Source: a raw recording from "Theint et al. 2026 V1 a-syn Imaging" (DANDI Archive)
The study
Thy1-jRGECO1a mice were injected in primary visual cortex (V1) with alpha-synuclein pre-formed fibrils, which seed aggregates, or a control solution, then imaged awake through a cranial window over the following months. The authors ask how cortical alpha-synuclein pathology affects spontaneous and visually evoked activity.

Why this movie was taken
It is one of many recordings, not chosen for its content. Awake head-fixed mouse 306, upper layers of V1, 3 months after injection; fibrils or control is not stated. Left: jRGECO1a fluorescence, brighter when neurons and their processes fire; it does not report aggregates. Right: dF/F of the same field against each pixel's 30th percentile, black 0% to white +73%; faint flickering grain is photon noise. By protocol, gratings in one of 8 directions were shown to the opposite eye for 1 s, then 3 s of gray; onsets and directions are not in the file. 150 frames, 0-59.6 s, 0.4 s apart, each averaging 4 raw frames (10 Hz), so fast events are blurred; excerpt of a 1500-frame recording. Pixels 1.1 µm. Rigidly aligned and smoothed; depth motion remains, bleaching uncorrected; may be rotated or mirrored.

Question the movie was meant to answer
Which cells or regions change fluorescence during grating presentation, when, and how strongly?

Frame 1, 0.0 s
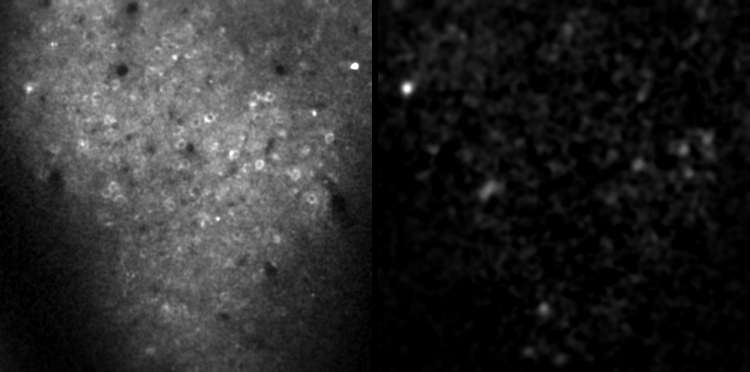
This is the upper cortex of V1 in an awake mouse, where Thy1-driven jRGECO1a labels mainly excitatory pyramidal neurons. Their somata appear as small rings because the indicator fills the cytoplasm and is largely kept out of the nucleus. The haze between them is neuropil, the unresolved dendrites and axons, and the round dark gaps are probably blood vessels, whose lumen holds no indicator. When a neuron fires, calcium enters through voltage-gated channels and binds the sensor, which brightens quickly and fades over several hundred milliseconds. In mouse V1 generally, many such cells prefer particular grating directions, so each stimulus should recruit a different subset, on top of spontaneous and movement-related activity. The study asks whether seeded alpha-synuclein pathology alters this balance.

Right now the network is mostly quiet, with sparse firing. One compact structure on the flank of the labelled area, a soma or process, is far above its baseline, while a ring-cell cluster and several scattered cells are modestly raised and the neuropil shows no common rise. The brightest spot in the raw image shows almost no dF/F, so its brightness probably reflects indicator content, perhaps accumulated protein, rather than current firing. Whether a grating is on cannot be told from this frame.

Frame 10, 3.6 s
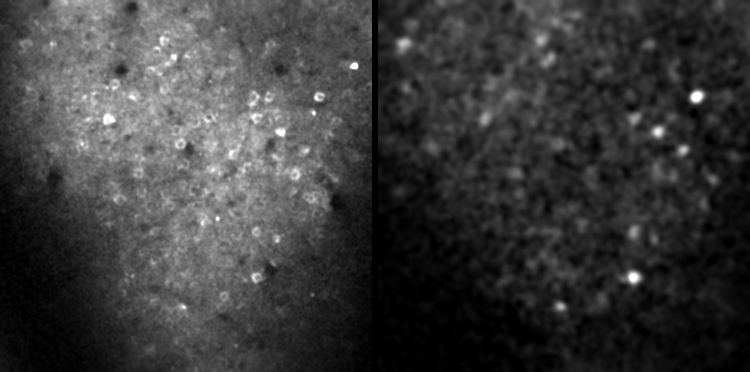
The network moves from sparse, uncoordinated firing into a shared burst of activity. The strongly active structure on the flank dims from about +80% to under +30% by 0.8 s, consistent with a brief calcium transient as the ion is pumped out and the sensor releases it. Signal also rises across the field at 0.4–1.2 s, but proportionally most in the poorly labelled margin, which holds little indicator to report calcium. That looks more like stray light, possibly from the stimulus screen, than like neuropil firing alone, though a few cells brighten with it. The population is at its quietest at 2.4 s.

By 3.2 s several separate ring-shaped somata have brightened, two of them strongly, and both remain high at 3.6 s. A cell beside a dark, probable vessel gap joins later, while the neuropil rises across much of the labelled tissue. Scattered cells active among quiet neighbours fit the intermingled tuning of mouse V1, and the neuropil rise suggests shared synaptic input. A grating is a plausible trigger, but if the stray light marks one, it ended nearly 2 s earlier; an arousal- or movement-linked event would look similar. The resting texture of the tissue stays in place, so a depth shift is an unlikely cause.

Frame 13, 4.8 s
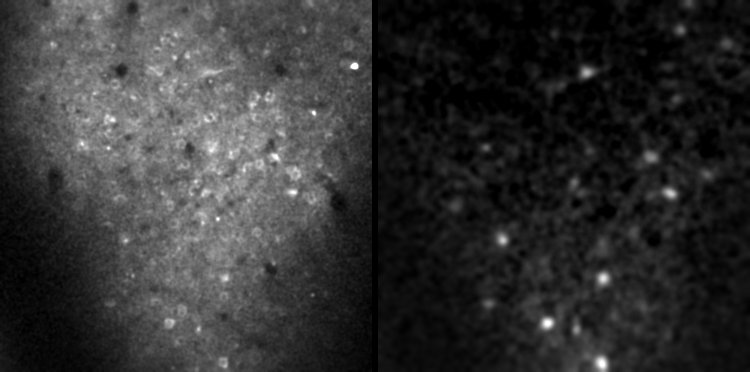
V1 probably responds to a grating here, with a new set of neurons firing as the shared burst fades. The burst goes first: the strong cell beside the vessel drops from about +94% to +39% by 4.0 s, another active soma holds until then, and by 4.4 s the neuropil rise has roughly halved, as calcium clearance would produce.

The poorly labelled margin brightens again at 4.4 s and peaks at 4.8 s, 4.0 s after its first flash and by a similar amount. That matches the stimulus cycle, so the light probably leaks from the screen while a grating is shown. In this window about half a dozen separated somata climb together, mainly in lower and central tissue, several reaching +50–75%, and an upper cell shows an oblique process, perhaps a dendrite. Some were already rising at 4.4 s and the resting texture of the tissue stays in place, so firing explains them better than a change of depth. A cell with little resting signal can show no ring until it fires. The lower tissue as a whole looks raised partly because stray light adds proportionally more to dim regions.

A selective subset among quiet neighbours fits direction or orientation tuning, though one presentation cannot show it.

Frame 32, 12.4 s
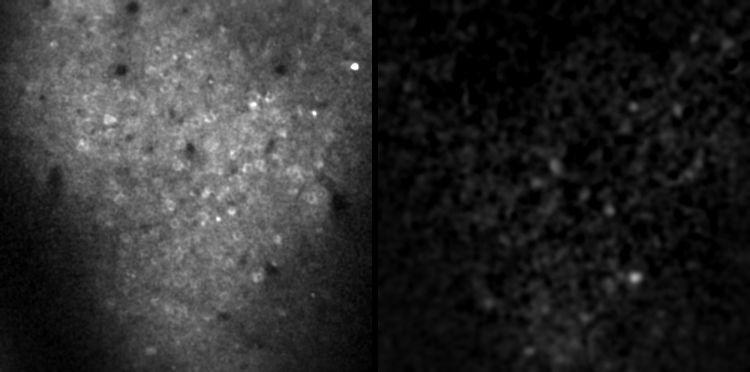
V1 lets the probable grating response decay and then fires further scattered bursts. The 4.8 s cells stay high at 5.2 s and mostly reach baseline by 6.0 s, well within the speed of jRGECO1a in Thy1 mice, whose visual responses halve in 110–180 ms (PMC6181368). At 6.0 s nearly the whole field also falls below baseline, too uniformly to read simply as silenced neurons; a change in detected light could contribute. Upper tissue then flares for one frame at 6.4 s, including a soma that led the 3.6 s burst.

The margin brightens at 8.8 s, again 4.0 s after the last flash, and starts to do so at 12.4 s, so it keeps the stimulus rhythm. Only a few cells respond at 8.8 s, and the strongest of 4.8 s stay quiet, as a different grating direction would produce, although one repeat of each proves nothing.

A soma near the lateral vessel peaks at 10.4 s. At 11.2 s ten or more separated somata brighten with the neuropil, several of them rings already visible at rest, and most have faded by 12.4 s. This burst, like the one at 3.6 s, begins more than a second after the light ended, so it falls in the gray period: a delayed response or spontaneous firing.

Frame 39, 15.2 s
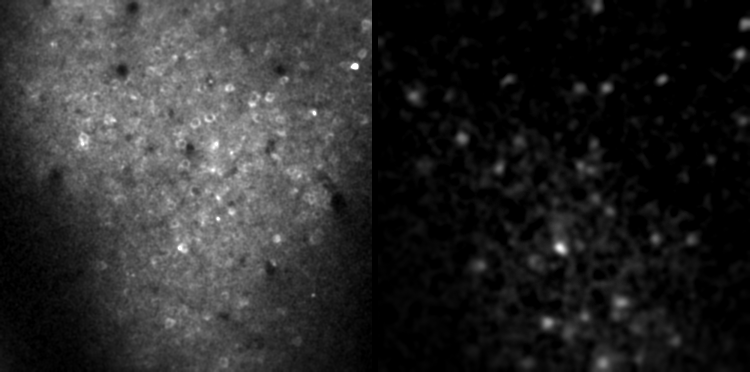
V1 meets another probable grating, then movement disturbs the view, and a scattered burst follows in the gray period. At 12.8 s the whole field rises, proportionally most in its poorly labelled margin and again 4.0 s after the previous flash, so much of this is probably screen light rather than neuropil firing. The rings smear at 13.2 s and the bright constant spot is displaced at 13.6 s, so responses to this presentation are hard to judge. The soma beside the lower vessel is bright at 12.4 s, weak by 12.8 s, back at 13.6 s and weak again at 14.4 s, which movement could produce as easily as repeated firing.

One upper soma is raised from 13.6 to 14.4 s and then fades, a believable calcium transient. At 14.8 s a dozen or more separated cells brighten with the central and lower neuropil, among them a lower soma that also fired at 4.8 s. By 15.2 s the neuropil has fallen and most cells dim, while one lower soma climbs to its peak, so that cell follows its own time course.

The burst peaks more than a second after the flash ended, so it is no direct response to grating onset; a delayed response or spontaneous firing would fit.

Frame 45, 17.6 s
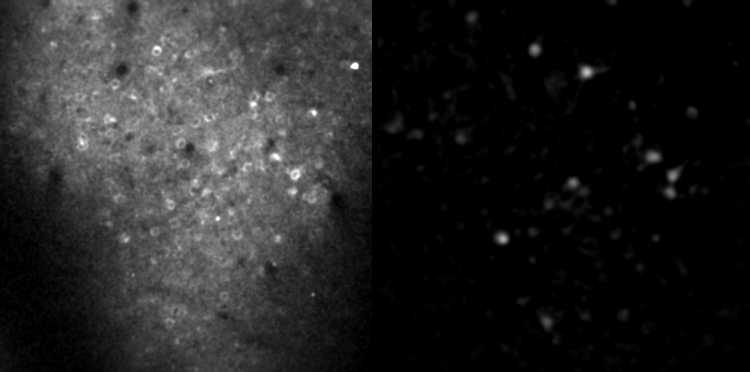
V1 gives its strongest response so far, in step with a probable grating. The 14.8 s burst has cleared by 16.0 s, including the late lower soma. At 16.4 s the margin brightens on its 4 s schedule and the neuropil rises; by 16.8 s three separated somata pass the top of the dF/F range, two near the vessel on the flank and one on the opposite side. Those three and an upper soma with a short process, probably a dendrite, were all raised in the 4.8 s flash, in the same places. The same ensemble returning in the same stimulus window is good evidence for visual drive, perhaps by a similar grating orientation.

The three stay high at 17.2 s and are fading at 17.6 s. The lone one was already climbing at 16.4 s and exceeds +140%, so it probably fired a strong spike burst. Lower and central neuropil rises by about 20%, more than the stray light accounts for, which suggests shared synaptic input. A lower soma bright at 16.4 s dims stepwise, as calcium clearance would produce.

The abrupt field-wide drop at 17.6 s follows the end of the flash, while the rings stay sharp. This response comes only about 2 s after the 14.8 s burst because that burst fell in the gray period.

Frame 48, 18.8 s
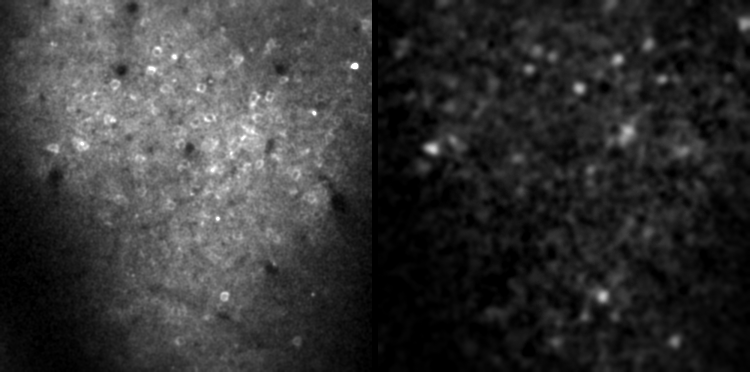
V1 drops into a brief trough, then starts another scattered response with different cells prominent. At 18.0 s nearly the whole field falls below baseline while many rings stay in place and readable, so calcium clearance from the previously active cells cannot explain it alone. The earlier trough at 6.0 s came at the same point in the stimulus cycle, just after the flash, so a fall in shared input after the grating may combine with reduced detected light.

By 18.4 s the neuropil rises broadly and two upper somata are bright, one of which was also active at 16.8 s. At 18.8 s both have dimmed, while another upper soma appears, a flank soma has climbed further and a central cluster strengthens beside a short process. A lower ring stays active throughout. These staggered courses, in tissue whose resting texture has not changed, suggest real firing rather than cells entering the plane.

The response begins about a second after the screen light ended, and the strongest cells of the grating window stay quiet. It therefore belongs to the gray period, as a delayed or offset response or as spontaneous firing.

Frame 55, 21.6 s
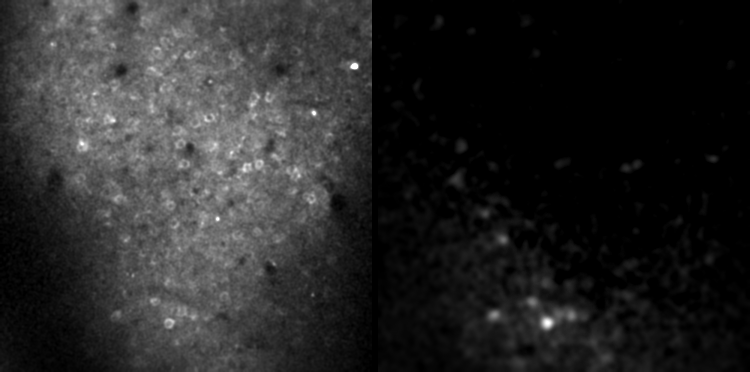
V1's shared response breaks up into staggered single-cell activity, and then a probable grating drives one lower neuron hard. The flank soma active at 18.8 s declines steadily to 20.0 s, a believable calcium decay. A soma near the lower vessel is high at 19.2–19.6 s, and a central ring becomes prominent only at 20.0 s, after the neuropil has begun to fall, so cells do not rise and fall together.

The margin brightens on schedule at 20.4–20.8 s. In that window a lower soma climbs from near baseline to about +140%, tops the display at 20.8 and 21.2 s and is still raised at 21.6 s, consistent with a strong spike burst. The same cell fired in the flashes at 4.8 and 16.8 s and in the 14.8 s burst. The two vessel-side cells that dominated at 16.8 s stay near baseline, so this grating recruits a different set, as another direction might. The resting texture is unchanged, which argues against a depth shift.

By 21.6 s most of the upper field is below baseline although many rings remain sharp, while lower tissue around the active soma stays slightly raised. This may reflect a lingering lower response after the grating rather than tilt or regional silencing.

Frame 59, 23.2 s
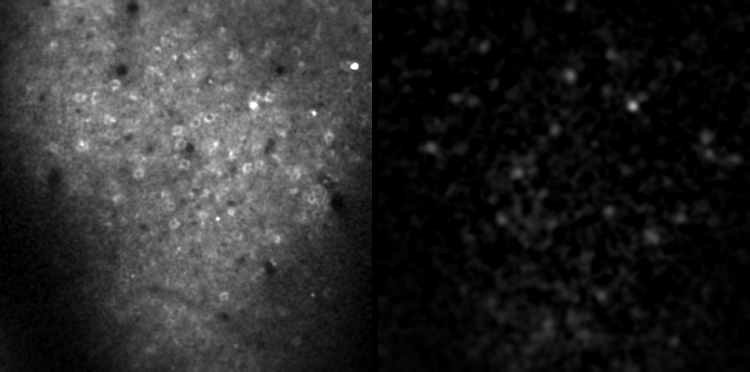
V1 fires another shared but staggered burst, with strong evidence of true calcium transients. By 22.0 s the upper field has recovered from its below-baseline state in one frame, while two flank somata and a few others are already bright. At 22.4 s the neuropil rises broadly, most clearly in the upper half; a third flank soma joins, a soma nearer the centre abruptly tops the range, and so does the soma near the lateral vessel that peaked at 10.4 s. The central soma dims at 22.8 s and is low by 23.2 s, yet its faint ring remains in place, as do the flank rings, so calcium clearance explains their decay well. Another upper soma brightens only at 22.8 s, and one beside an upper ring pair at 23.2 s. The lower ring cluster has faded stepwise by then, as calcium clearance would also produce.

The margin flashes recur every 4.0 s and peaked last at 20.8 s, so this burst starts well under a second after the grating probably ended. The vessel-side soma has now peaked more than once at this point in the cycle, which suggests an offset or delayed response. The shared rises themselves follow the flashes at variable delays, so their own average spacing is a poor guide to the stimulus.

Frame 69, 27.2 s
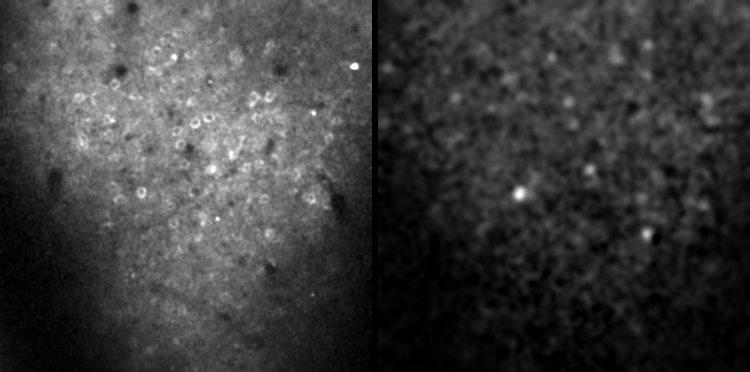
V1 passes from staggered firing in neighbouring cells through a probable grating response and a deep trough into a broad rise. In the upper cluster, three adjacent cells take turns. The one active at 23.2 s gives way to a ring-pair member at 24.0 s, then to a neighbour just below by 24.4 s. The second cell's ring stays visible as its signal falls, favouring calcium clearance over leaving the plane.

The margin flashes on schedule at 24.4–24.8 s, and the two vessel-side somata of the 16.8 s response fire again at about +40%, with the upper soma and its process. The strong cell on the opposite side stays silent, so the ensemble returns only in part, as a related but different grating might cause. Scattered signal remains at 25.2 s.

The field is then low from 25.6 s and lowest at 26.4 s although many rings remain readable, so reduced detected light may add to a fall in shared input. By 27.2 s neuropil rises across upper and central tissue and one soma tops the range, while a bright-dark pair beside another active soma shows slight displacement. This rise is largely an upper-field event, weaker overall than the 16.8 s response, and comes in the gray period nearly 2 s after the light ended.

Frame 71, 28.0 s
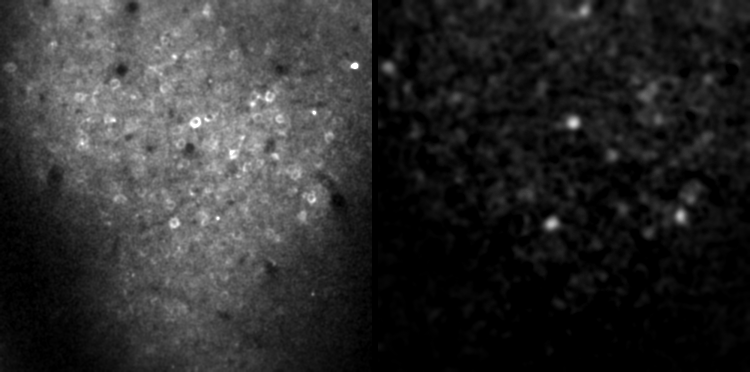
V1's broad rise collapses within 0.8 s, while separate neurons fire in turn. The neuropil, already lower at 27.6 s, has largely subsided by 28.0 s, especially in the lower tissue. The soma that topped the range falls stepwise to a small remainder, a course calcium clearance explains well.

A flank soma beside the vessel brightens at 27.6 s and starts to fade at 28.0 s, while the ring next to it stays readable, which favours real firing. At 28.0 s an upper-central ring cell brightens strongly. Its ring was in place beforehand, making this the clearest new calcium transient, probably a spike burst. A lower soma brightens as well, where only a faint ring showed at 27.2 s; a cell with little resting signal would look the same when it begins to fire.

These cells fire more than 2 s after the last screen flash and before the next is due, so they are active in the gray period. They could reflect delayed responses or ongoing spontaneous firing.

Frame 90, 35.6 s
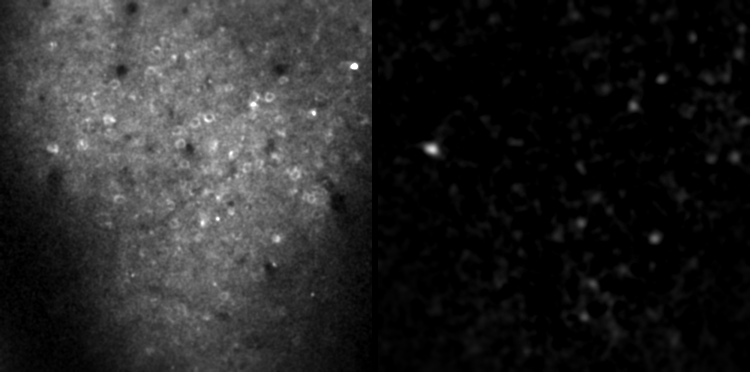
V1 answers two probable gratings with different cells, and otherwise fires sparsely between troughs. The margin flashes at 28.8 s, when the strong cell of 16.8 s on the opposite side from the vessel again passes +100%, with one vessel-side partner at half that and a central soma that also fired at 8.8 s. All are near baseline by 30.0 s; the central ring remains in place, so calcium clearance explains the decay. Almost the whole field is below baseline at 30.4 s although rings stay sharp. The soma near the lateral vessel then peaks at 30.8 s and a second flank soma at 31.2 s, soon after the flash, as the first did at 22.4 s.

Neuropil rises diffusely from 32.0 s, and the flash at 32.4–32.8 s adds screen light, proportionally most in lower tissue and the margin. A few lower somata respond at 32.8 s while the 28.8 s cells stay quiet, fitting a different direction. That additive light, rather than tilt, probably explains much of the raised lower tissue.

Three upper somata are bright at 34.4 s, and a weak shared rise follows at 35.2 s. One flank soma with a short process now stands out. It fired in the same place at 18.8–20.0 s, so this is probably firing.

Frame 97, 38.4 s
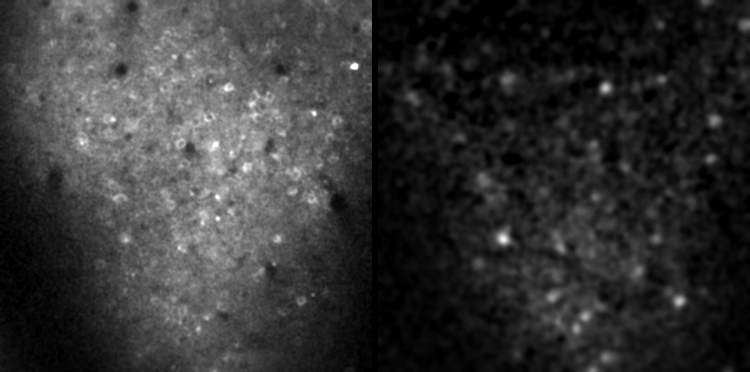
V1 rises from near silence into a strong, probably grating-driven response that runs on after the stimulus. The flank soma that dominated at 35.6 s is down to under a quarter by 36.0 s, within the speed of jRGECO1a in Thy1 mice (PMC6181368), so brief firing remains its likeliest cause. The margin flashes at 36.4–36.8 s. At 36.8 s the lower soma near the labelled margin passes +110%, and two vessel-side somata and the upper soma with its process also reach the top of the display. This is the ensemble of 4.8 and 16.8 s, whose parts also fired at 24.8 and 28.8 s. Its return in the same window argues for visual drive rather than chance or a change of plane.

By 37.6 s the vessel-side pair has dimmed, as calcium clearance would produce, but the lower neuropil climbs further, to about 25% at 37.6–38.0 s after the screen light has gone, and dozens of cells brighten at 38.0 s. The resting texture is slightly disturbed then, so movement may exaggerate this late surge. The lower soma stays high, sags to about half at 38.0 s and recovers at 38.4 s, so renewed firing or a small movement is possible. Above, activity passes from one soma to its neighbour.

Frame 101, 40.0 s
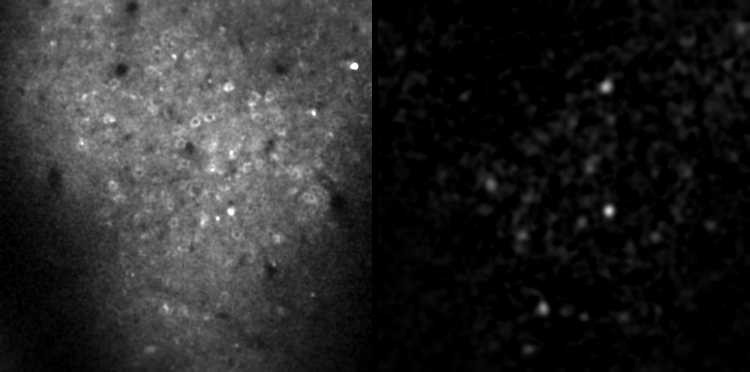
V1 shifts from the tail of its shared burst to sparse, sequential firing in individual neurons. The neuropil signal lingering in the lower tissue has fallen steeply by 38.8 s and most of the field is near or below baseline by 40.0 s, which fits calcium clearance.

The upper soma already active at 38.4 s peaks at 39.6 s and then dims while its cell body stays in place, so it probably fired again before calcium was cleared. A central soma, faintly visible from 38.8 s, jumps near the top of the range only at 40.0 s, another convincing transient, probably from a spike burst. Between them, one cell is bright at 39.2 s and its neighbour at 39.6 s.

The lower soma near the labelled margin, a leading cell of the grating window, is nearly back to baseline by 39.2 s, while a row of lower spots appears at 39.6 s and an upper ring pair becomes clear. The resting texture stays in place, so these changes need no large shift in depth.

All of this falls in the gray period, more than a second after the last screen flash. Firing this staggered, without a strong common neuropil rise, looks more spontaneous than grating-locked, though a delayed response cannot be excluded.

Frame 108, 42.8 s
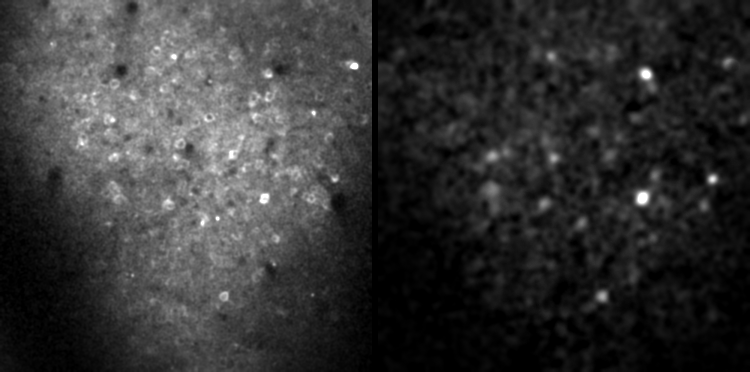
V1 responds to another probable grating with a few lower cells, passes through a trough, and then launches a scattered burst. The upper and central somata active at 40.0 s fade through 40.4 and 40.8 s, the central one faster, a pace calcium clearance fits. The weak, diffuse rise at 40.4–40.8 s comes with the scheduled flash and is strongest in proportion at the margin, so screen light makes up much of it. Real firing accompanies it: a cell near the lateral margin is strong at 40.8 s and a lower soma tops the range at 41.2 s. The ensemble that dominated at 36.8 s stays quiet, as a different direction might cause.

The shared signal collapses by 41.6 s. One central soma stands out through that trough, is brightest around 42.4 s, then dims at 42.8 s with its ring still in place, good evidence for a real calcium transient. At 42.4 s neuropil rises and several separated somata brighten. By 42.8 s an upper vessel-side soma, already climbing, tops the range, which fits a spike burst. A second soma does so abruptly where no clear ring was visible, probably firing from a dim resting state.

The two rises come about 2 s apart because the first coincides with the flash and the second falls in the gray period.

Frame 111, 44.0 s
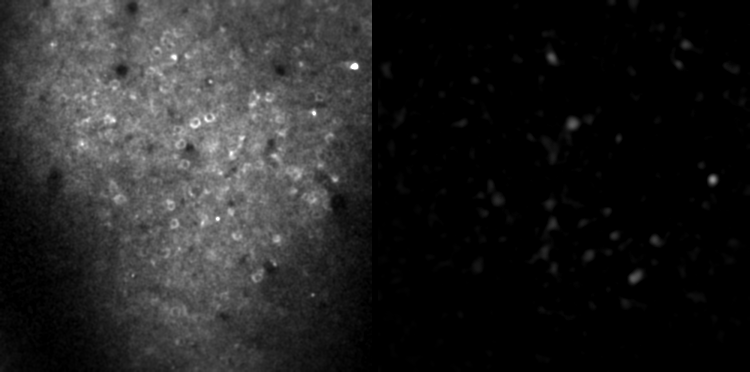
V1's scattered burst breaks up within about a second, and the field then drops into another trough. The soma that abruptly topped the range at 42.8 s has lost most of its signal by 43.2 s. In Thy1-jRGECO1a mice visual responses halve in 110–180 ms (PMC6181368), so calcium clearance after a short burst can account for that fall without a passage through the focal plane. The upper vessel-side soma dims stepwise to 44.0 s, as clearance would also produce.

At 43.2 s, as neuropil stays raised through central and lower tissue, two adjacent central cells are active. One dims by 43.6 s and its neighbour by 44.0 s, with traces of both bodies remaining, which supports real transients. A soma at the lower vessel brightens at 43.2 s as another lower cell fades, a further sign that cells follow their own time courses. The flank soma beside the large vessel stays raised throughout.

By 44.0 s almost everything is below baseline, yet the rings match those at 43.6 s, so reduced detected light probably adds to any real fall in activity.

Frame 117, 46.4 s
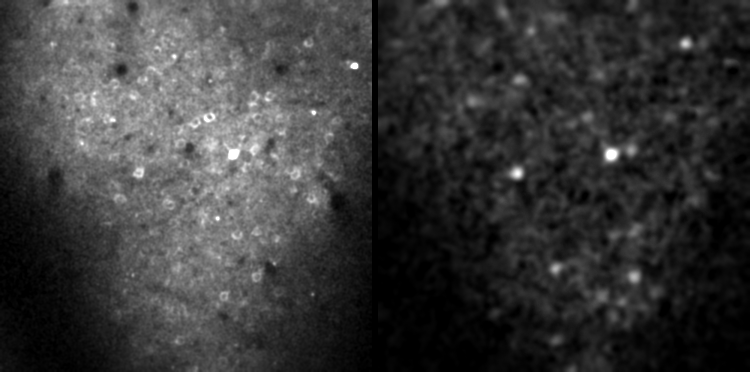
V1 passes through a weak grating window and a deep lull and then bursts abruptly, with strong firing in a few cells. The diffuse rise at 44.4–44.8 s coincides with the scheduled flash, is largest in proportion at the margin and recruits no strong somata, so it is probably mostly screen light; this grating evoked little in the visible cells. At 45.6–46.0 s almost everything is below baseline although many upper rings stay readable, again too uniform to be silencing alone. Earlier deep troughs at 6.0 and 18.0 s came at the same point, soon after the flash.

By 46.4 s, within one frame, the neuropil signal is up across most of the field and a central soma tops the range, its whole body bright beside a weaker neighbour. A faint body was already there at 44.0 s, so a spike burst is plausible. A bright flank soma fired in the same place at 20.0 and 22.4 s, so it too is probably firing, as may two lower cells.

This burst starts roughly a second after the flash ended, much as the 22.4 s burst did. A delayed or offset response is possible, though spontaneous firing remains an alternative.

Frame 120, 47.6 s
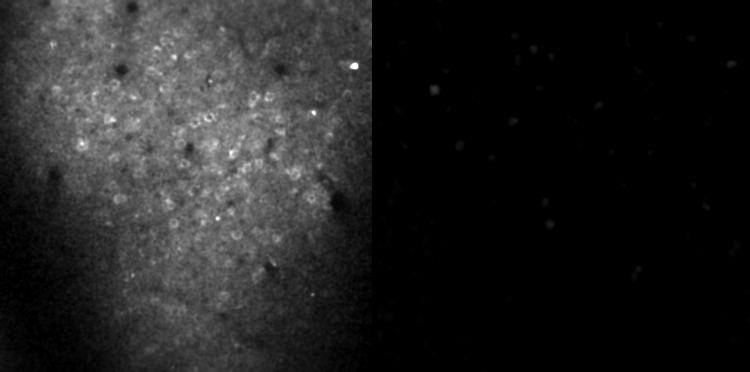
V1's abrupt burst breaks into staggered firing and then drops into a field-wide trough within 1.2 s. The central soma that topped the range dims stepwise through 46.8 and 47.2 s, and a trace of its body remains at 47.6 s. That course supports the spike burst suggested earlier, with calcium then being cleared. Two cells beside it are raised at 46.8 s, as is an upper soma with a short process, probably a dendrite. The upper cell's ring was faintly present beforehand and persists as its signal falls, so it probably fired.

The flank soma falls by stages, to about half at 46.8 s and near baseline at 47.2 s, as calcium clearance would produce. A soma near the labelled margin and a central one stand out only at 47.2 s, as lower-field neuropil falls first, and probably represent new firing.

By 47.6 s almost everything is at or below baseline while many upper rings stay sharp, so reduced detected light probably adds to the real decline.

